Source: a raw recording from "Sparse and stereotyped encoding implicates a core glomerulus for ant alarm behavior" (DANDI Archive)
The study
The authors image the antennal lobe, the brain's first smell centre, in living clonal raider ants (Ooceraea biroi), and ask how alarm pheromones are represented across its glomeruli and how alike this is between individuals. Odours include four alarm pheromones, general odorants and a paraffin oil control.

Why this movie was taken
It is one of many recordings, each of one odour in one ant, and was not chosen for what it shows. A transgenic worker, 97-104 days into adulthood, expresses GCaMP6s in olfactory sensory neurons, whose axons end in the glomeruli; brightness rises with calcium. The alarm pheromone 4-methyl-3-hexanol (48%) was given from 2.3 to 7.3 s. Right antennal lobe, two-photon; up is lateral, right is anterior, though the picture may be rotated or mirrored. Left panel: fluorescence, dim planes brightened. Right panel: largest rise over the first two volumes (dF/F), black 0% or less, white +271%; falls are not shown. Maximum projection of 8 of 33 planes (35-140 µm deep), so depths overlap. 40 volumes, about 1.2 s apart, 0 to 47.18 s; 0.385 µm per pixel. Sideways movement was reduced plane by plane; remaining movement or depth drift can cause speckle, patches or bright edges at right. Bleaching is not corrected.

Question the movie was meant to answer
Does calcium in the sensory axons change around the odour, and if so where, when and for how long?

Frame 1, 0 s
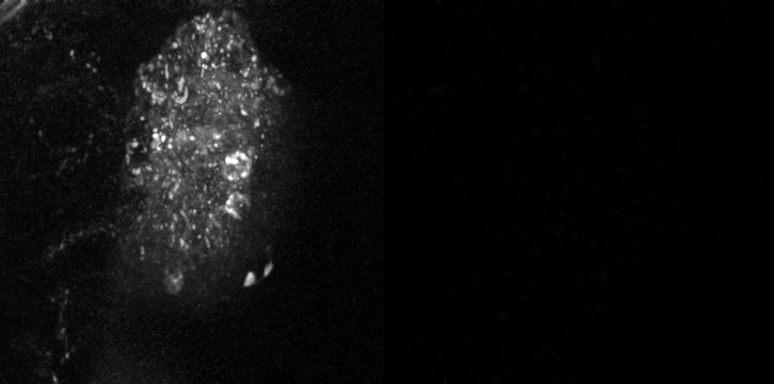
The antennal lobe is at rest, about two seconds before the alarm pheromone arrives. Olfactory sensory neurons run from the antenna into this lobe, where their axons end in glomeruli, small knots of neuropil where they synapse onto projection neurons and local interneurons. In insects generally, neurons expressing the same odorant receptor converge on the same glomerulus, so an odour becomes a spatial pattern of active glomeruli; clonal raider ants have about 500 of them. When receptors open and the neurons spike, calcium enters the axon terminals and GCaMP6s brightens. Because only the sensory neurons carry the sensor, the movie reports the input to the lobe, not its output.

The axons fill the lobe with uneven resting fluorescence: fine puncta and short strands, probably terminals and axon bundles, and two rounded, bright-rimmed structures along one edge that look like single glomeruli. This brightness mixes sensor amount, axon density and resting calcium, so it does not identify active neurons. The dF/F map is almost empty, but this volume is part of its own baseline, so that is expected and does not prove silence. The test is whether 4-methyl-3-hexanol recruits few glomeruli or many, and how long their calcium stays raised.

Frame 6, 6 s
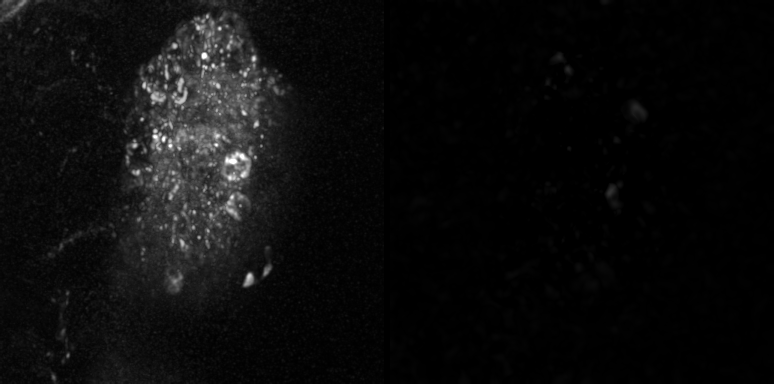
A small set of sensory axons now begins to respond: calcium rises in a few places while 4-methyl-3-hexanol is still being delivered. The dF/F map is near empty through 5 s, then at 6 s shows a rounded, glomerulus-sized patch on the anterior side of the lobe, a second beside the smaller bright-rimmed glomerulus, and fainter spots toward the lateral end. Most of the lobe stays dark, so the input looks sparse so far. The rises are modest on this scale and hardly visible in raw fluorescence, so the responding axons are not simply the brightest ones at rest.

The onset falls about 2.5 to 3.7 s after the nominal odour start. Odour travel to the antenna probably accounts for much of this lag, with GCaMP6s kinetics adding a little; receptor transduction is usually far faster. Resting puncta keep their places, which argues against sideways movement, but a depth shift remains possible until the patches persist.

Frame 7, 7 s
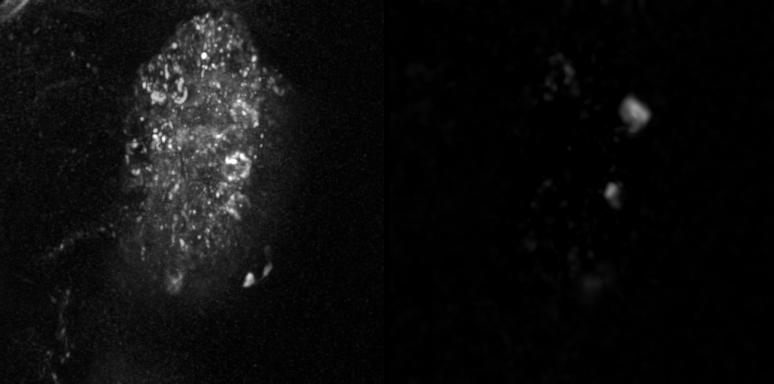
The same sensory axons are now driven much harder, and the input stays concentrated in two places rather than spreading. In one volume the anterior glomerulus goes from a faint rise to a strong one, its peak growing about fourfold to roughly 160% dF/F, and fills out to a compact whole. It now also stands out in raw fluorescence, where it was barely visible before. The patch beside the smaller bright-rimmed glomerulus strengthens two- to threefold, most in its lateral part. Continued firing of axons sharing one receptor would explain such a rise confined to a single glomerulus, with slow GCaMP6s accumulating the signal.

Growth in the same places makes noise unlikely. The smaller rimmed glomerulus changes outline slightly in raw fluorescence, so some depth shift could contribute there. A weak cluster near the lateral end grows, and a diffuse medial patch remains faint; both may be weaker inputs. Odour delivery is just ending, so the peak may still be ahead.

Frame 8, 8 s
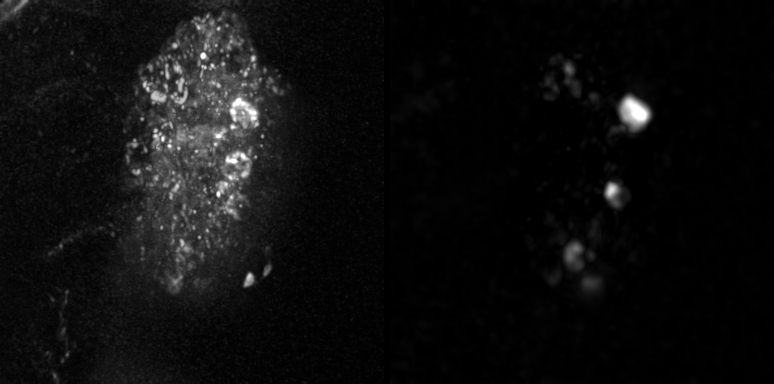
Sensory input to the lobe is still climbing just after the nominal end of the odour pulse, and a third site has joined it. The anterior glomerulus reaches the top of the dF/F scale in its anterior part, so its true peak is already clipped. Its raw fluorescence now shows a bright rim around a dimmer core. In hornets, receptor axons form a claw-like innervation of a glomerulus's outer rim (PMC5469875), and a similar layout could explain that rim. The neighbouring patch also strengthens, still unevenly, and the weak cluster near the lateral end roughly doubles.

In the medial lobe, a rounded, lobed patch rises where there was only a faint trace, beside the older diffuse one, which also strengthens. It may be a glomerulus whose axons carry a less sensitive receptor, so it lags. Its raw fluorescence brightens as a rounded network while the streaks and puncta around it keep their resting places, which favours calcium entry over sideways movement. Continued growth fits odour lingering at the antenna plus slow GCaMP6s. Most of the lobe stays dark, so recruitment remains sparse.

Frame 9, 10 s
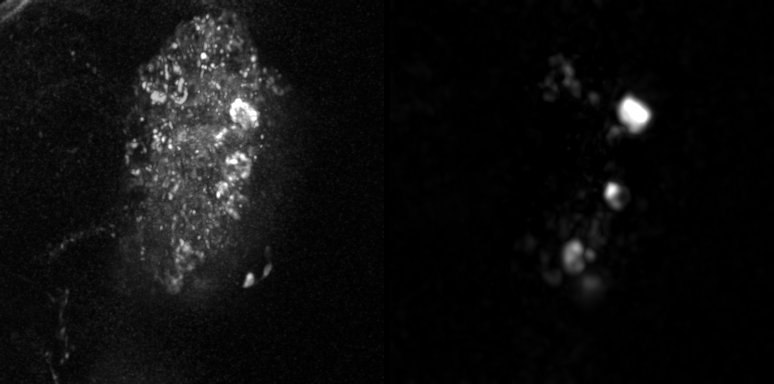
Sensory axons keep accumulating calcium about two seconds after the odour valve nominally closed, but the inputs no longer move together. The anterior glomerulus now stays at the top of the dF/F scale across about two fifths of its area, so its true peak is hidden; its raw fluorescence also brightens. The second strong glomerulus gains about a fifth and touches the top of the scale in a small spot. The lobed medial glomerulus climbs most in proportion, by about half, along with a small spot beside it and a weak patch next to the anterior glomerulus, while the lateral cluster has levelled off or begun to dim.

The medial patch kept its outline while brightening, which again points to real calcium entry. Odour probably still lingers at the antenna, with axons differing in sensitivity or adaptation. The second glomerulus keeps the same bright lateral part and dim anterior side, so the asymmetry is stable: perhaps uneven innervation, or two glomeruli overlapping in depth. Recruitment remains sparse.

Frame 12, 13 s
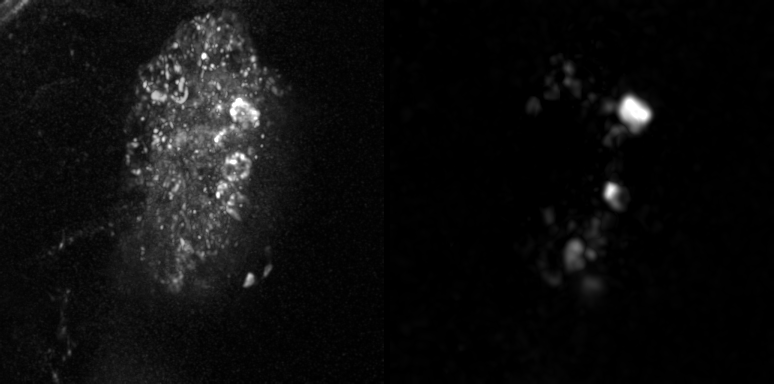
Sensory input to the lobe has passed its crest and is falling, at different rates in different glomeruli. The lobed medial glomerulus, last to join, held to about 11 s and has since lost about a quarter of its signal. The anterior glomerulus was broadest at the top of the dF/F scale at 10 to 11 s; by 13 s that clipped area has shrunk by about a third, a faint seam shows, and its raw fluorescence has dropped too, so its calcium is already coming down. The second glomerulus has barely changed. Unequal decline argues against uniform bleaching; it could reflect different receptor sensitivities as odour thins, or different adaptation.

Calcium remains high almost six seconds after the valve nominally closed. GCaMP6s decay contributes, but lingering odour and continued firing probably do too. Two weak patches, one just posterior to the anterior glomerulus and one in the posterior lateral lobe, appear together in the single 12 s volume and persist. Their shared, abrupt onset after the strong inputs have crested suggests a small depth shift more than late recruitment, though weak late input remains possible. Strong recruitment remains confined to the same three sites.

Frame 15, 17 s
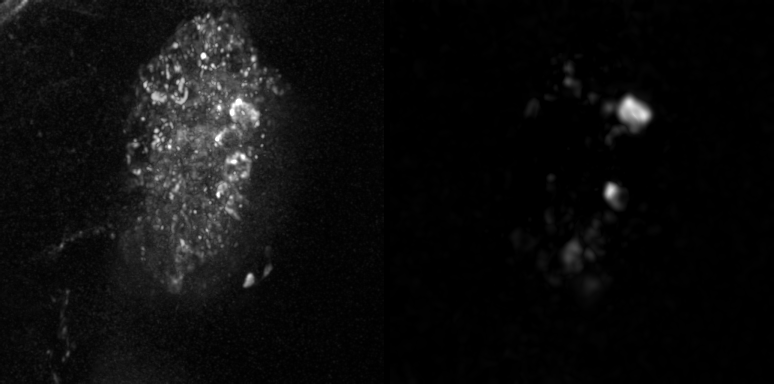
Calcium is now draining from all three strongly driven inputs, and no further strong site has joined. The anterior glomerulus drops off the top of the dF/F scale step by step, so its interior can be read again: two bright areas, with a dimmer seam between them that was only hinted at 13 s. That seam may be a core with fewer receptor axons, as the rim in raw fluorescence suggests, or a border between two glomeruli overlapping in depth.

The lobed medial glomerulus loses more than a third of its signal, and the posterior lateral patch also fades. The anterior glomerulus loses about a quarter and the second slightly less, about a fifth, while the lateral cluster's brightest spot hardly changes. The latest-recruited strong input is thus the fastest to fall, as expected if its axons need more odour, though faster adaptation is possible.

Almost ten seconds after the valve nominally closed, the two strongest inputs remain well above baseline. GCaMP6s usually decays within a few seconds, so lingering odour, continued firing or slow calcium clearance probably sustains them.

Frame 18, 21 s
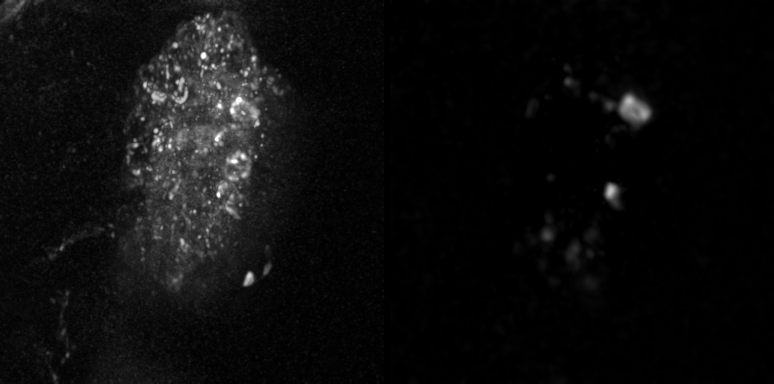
Calcium keeps draining from the sensory axons, with the anterior and second glomeruli still clearly active more than 13 s after the valve nominally closed. The anterior glomerulus loses about a third of its signal since 17 s. Its dim seam now reads as a small core enclosed by a brighter ring, matching the rim in raw fluorescence; this favours one glomerulus with axons mainly in its outer layer over a border between two. Because dF/F divides by resting brightness, sparse axons alone would not darken the core unless unresponsive background light contributes there.

The second glomerulus keeps its bright lateral part and declines only half as much, so the two now peak at about the same level, near 200%, and the second has the higher average. The largest response is thus no longer the strongest, which sensitivity alone does not easily explain. The lobed medial glomerulus has sunk to a faint trace, consistent with less sensitive axons dropping out first as odour thins or with faster adaptation.

A small spot appears in the posterior medial lobe at 21 s, as the weak patch beside the anterior glomerulus also steps up. That coincidence favours movement over spontaneous firing; the spot needs to persist before it counts as late input.

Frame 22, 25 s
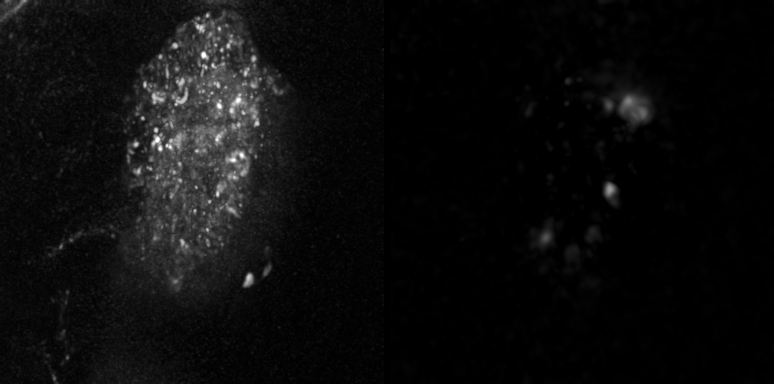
Calcium in the anterior glomerulus keeps falling faster than in the second glomerulus, so the second is now clearly the stronger input. The anterior one drops most sharply between 21 and 22 s and then more gently, and its rim in raw fluorescence breaks up into separate puncta by 25 s. The second loses about a fifth of its peak against a third for the anterior one, and still peaks near 160% dF/F almost 18 s after the valve nominally closed.

This further weakens the idea that sensitivity alone sets the order of decay, because the input with the largest response is not the longest lasting. Differences in adaptation, odour unbinding or calcium clearance probably contribute. Part of the anterior loss may be depth drift, since a haze around that glomerulus and scattered speckle appear together by 24 to 25 s.

The posterior medial spot has persisted through every volume since 21 s, so it is not a single-volume flicker. It could be weak late input, but its broadening alongside the speckle leaves drift possible. The lobed medial trace dims further and then only fluctuates.

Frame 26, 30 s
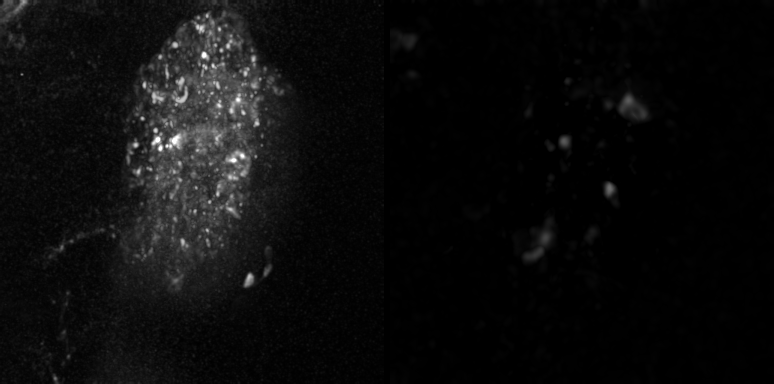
Odour-driven calcium goes on draining, while new signals appear that probably owe much to depth drift. The anterior glomerulus loses about half its signal and fades unevenly to a wedge around its dim core. The second glomerulus is also fading steadily, losing more than a third of its signal on average and somewhat less at its peak, but it is still active almost 23 s after the valve nominally closed, so it remains the longest-lasting strong input.

At 27 s a compact spot jumps up in the central lobe within one volume, with a matching bright punctum in raw fluorescence, then stays nearly level. A patch appears at the same time well outside the lobe, where no glomerulus responding to odour should lie. Their shared timing favours tissue moving into view, though spontaneous firing could explain the central spot. From 28 s a curved patch grows beside the posterior medial spot and matches a faint rim in raw fluorescence; persistence alone therefore no longer supports late input there.

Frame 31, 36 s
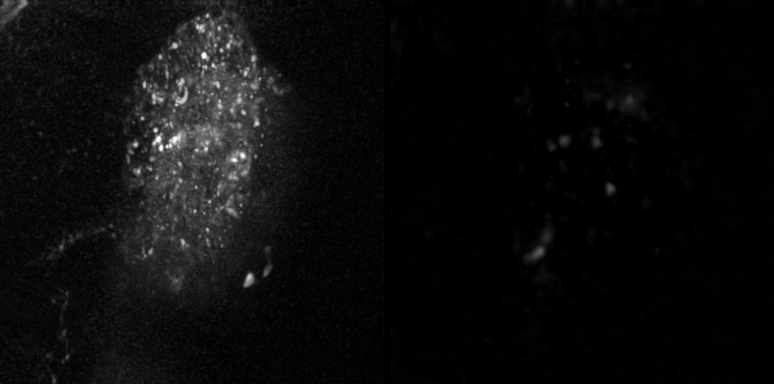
The two strongest inputs are returning toward rest about 29 s after the valve nominally closed. The anterior glomerulus still shows its ringed wedge at 30 s, then fades until by 36 s only a faint haze with a small speck remains. That haze no longer follows the glomerulus's outline, so some of it may be depth drift rather than leftover axonal calcium. The second glomerulus shrinks to a compact core and loses a further third of its peak, continuing the same steady decay, so its calcium still outlasts the anterior one's. The lobed medial trace is essentially gone.

The patch outside the lobe fades almost completely, while the central spot dims by only about a third. This separation weakens my argument that their shared onset means one shared cause, though drift can affect each depth differently. The posterior medial curved patch brightens while the odour-driven inputs decay, which makes drift likelier there. Another spot, posterior to the fading anterior glomerulus, jumps up at 36 s; one volume cannot distinguish spontaneous firing from movement.

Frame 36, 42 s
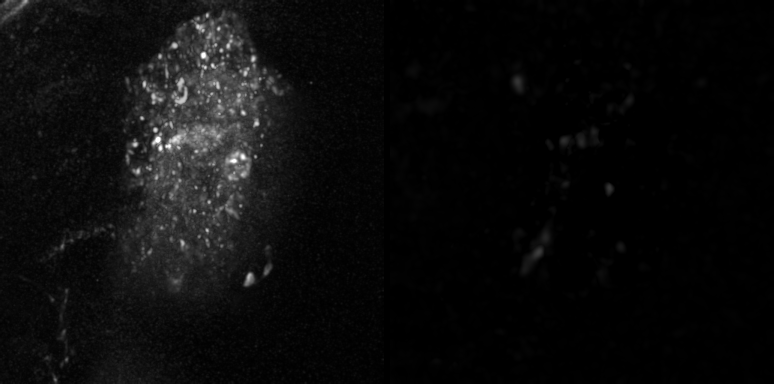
The sensory axons driven by 4-methyl-3-hexanol are now close to rest, about 35 s after the valve nominally closed. The haze left around the anterior glomerulus fades through 40 s and then breaks into a faint streak, and no strong glomerulus-sized signal remains anywhere in the lobe. The second glomerulus keeps a small core that dims again by about a third in the same place, so this is probably the tail of the odour response. The compact central spots do not follow that decay and cannot be read confidently as part of it.

What else changes now is probably mostly tissue position. A spot appears abruptly at the posterior lateral margin at 41 s together with faint patches outside the lobe. The posterior medial curve stretches into an oblique streak. In raw fluorescence a rimmed glomerulus at the anterior edge fills out and the central band brightens, yet dF/F at that glomerulus stays near zero, which argues against renewed calcium entry there. The spot first seen at 36 s dims, then gives way to a row of small spots, which favours movement over spontaneous firing.

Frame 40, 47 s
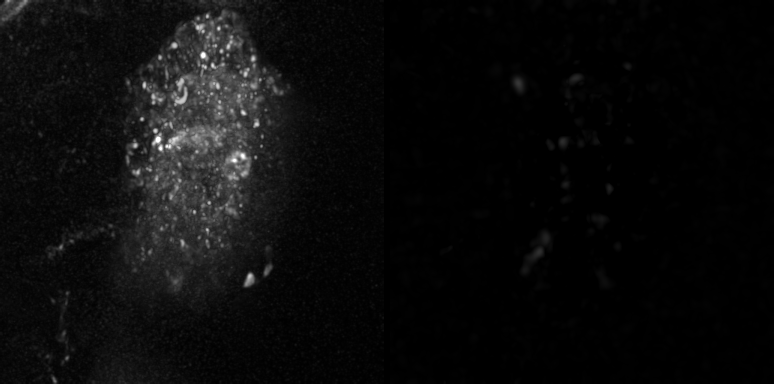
Sensory input to the lobe stays near rest to the end of the recording, about 40 s after the valve nominally closed. The second glomerulus's small core fades a little more, and none of the three strongly driven glomeruli brightens again, so the axons give no sign of a second wave or a delayed response.

The remaining dF/F signals behave unlike draining calcium. The posterior lateral spot stays nearly level, the posterior medial streak dims only slightly, and the central row of spots weakens, partly returns and weakens again. A thin arc appears in the lateral lobe at 45 s without a matching glomerulus-wide rise, so a shifted tissue edge is likelier than renewed firing.

Overall, 4-methyl-3-hexanol probably drove a sparse input: three strong sites rose from about 6 s, crested near 10 to 11 s and drained over the next 25 to 30 s at different rates, fastest in the medial site (time constant about 6 s), then the anterior (about 9 s), then the second (about 14 s). One trial without its paraffin oil control cannot establish odour specificity, and the unshown planes could hold other responding glomeruli.

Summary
Olfactory sensory neurons carry odour signals from the antenna into glomeruli, and GCaMP6s reports calcium in their axons. At rest (0 s) the lobe shows uneven fluorescence but almost no dF/F. Calcium begins to rise at two sites at 6 s, late in the 4-methyl-3-hexanol pulse, and climbs steeply by 7 s. A lobed medial site joins by 8 s. The anterior glomerulus reaches the top of the scale by 8 s, so its true peak is unknown, and the strong inputs crest at about 10 to 11 s.

Calcium then drains at different rates. The medial site is a faint trace by 21 s. The anterior glomerulus is matched by the second one at about 21 s, falls clearly below it by 25 s and is nearly gone by 36 s, when the second still keeps a small core. Lingering odour, continued firing and slow calcium clearance probably prolong the response beyond GCaMP6s decay alone. Weak patches that switch on within single volumes, at 12 s, 21 s and repeatedly from 27 s, probably reflect depth drift more than firing. No strong odour-driven input remains from 42 to 47 s.

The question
Yes, calcium changes around the odour, but the movie answers only partly. It rises from 6 s, mainly in the anterior glomerulus, the patch beside the smaller rimmed glomerulus and a lobed medial site, with weaker patches elsewhere. The 8 s and 17 s frames show this pattern, and the 30 s and 47 s frames show its loss. The anterior response is the clearest: compact, stable in place and lasting roughly 25 to 30 s. The second site's neighbour changes outline in raw fluorescence, but a second recording of this odour in the same ant drives the same three places at the same time, so all three are probably real inputs. In that ant's recording of the ketone alarm pheromone 6-methyl-5-hepten-2-one, none of the three shows a comparable rise around the odour, so they are not simply answering the puff of air. Sparse input also fits earlier work, in which other alarm pheromones activated only a small fraction of this ant's glomeruli (PMC11265976). Late patches are doubtful. Without the paraffin oil control, a solvent response is not fully excluded, and hidden planes and undisplayed falls leave the full pattern unknown.

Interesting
1. The input with the largest response is not the longest lasting: the second glomerulus outlasts the anterior one (time constants about 14 and 9 s). Their receptors may differ in odour unbinding, adaptation or calcium clearance. The same order, with the medial site fastest, recurs in the second recording from this ant, so I am fairly confident in the order, less in the cause. Repeated trials at several concentrations, with odour measured at the antenna, would test it.

2. The anterior glomerulus shows a dim core within a brighter ring as it decays (21 and 30 s). Responsive axons may end mainly in its outer layer, or two glomeruli may overlap. I am fairly sure of the ring but unsure of its meaning. Single-plane imaging and axon and synapse staining would separate these.

3. The larger rimmed glomerulus, among the brightest at rest, shows almost no rise in dF/F. Its raw fluorescence instead falls by more than a quarter by 25 s, about twice the loss in the rest of the lobe, which could be bleaching, depth drift or reduced firing. Its axons may express more sensor, fire spontaneously, or respond to other odours; it brightens after the ketone in the same ant, though drift there is strong. I am moderately confident that this odour does not excite it, but not in the cause of the fall. Signed dF/F, an odour panel and a calcium-independent marker would test this.

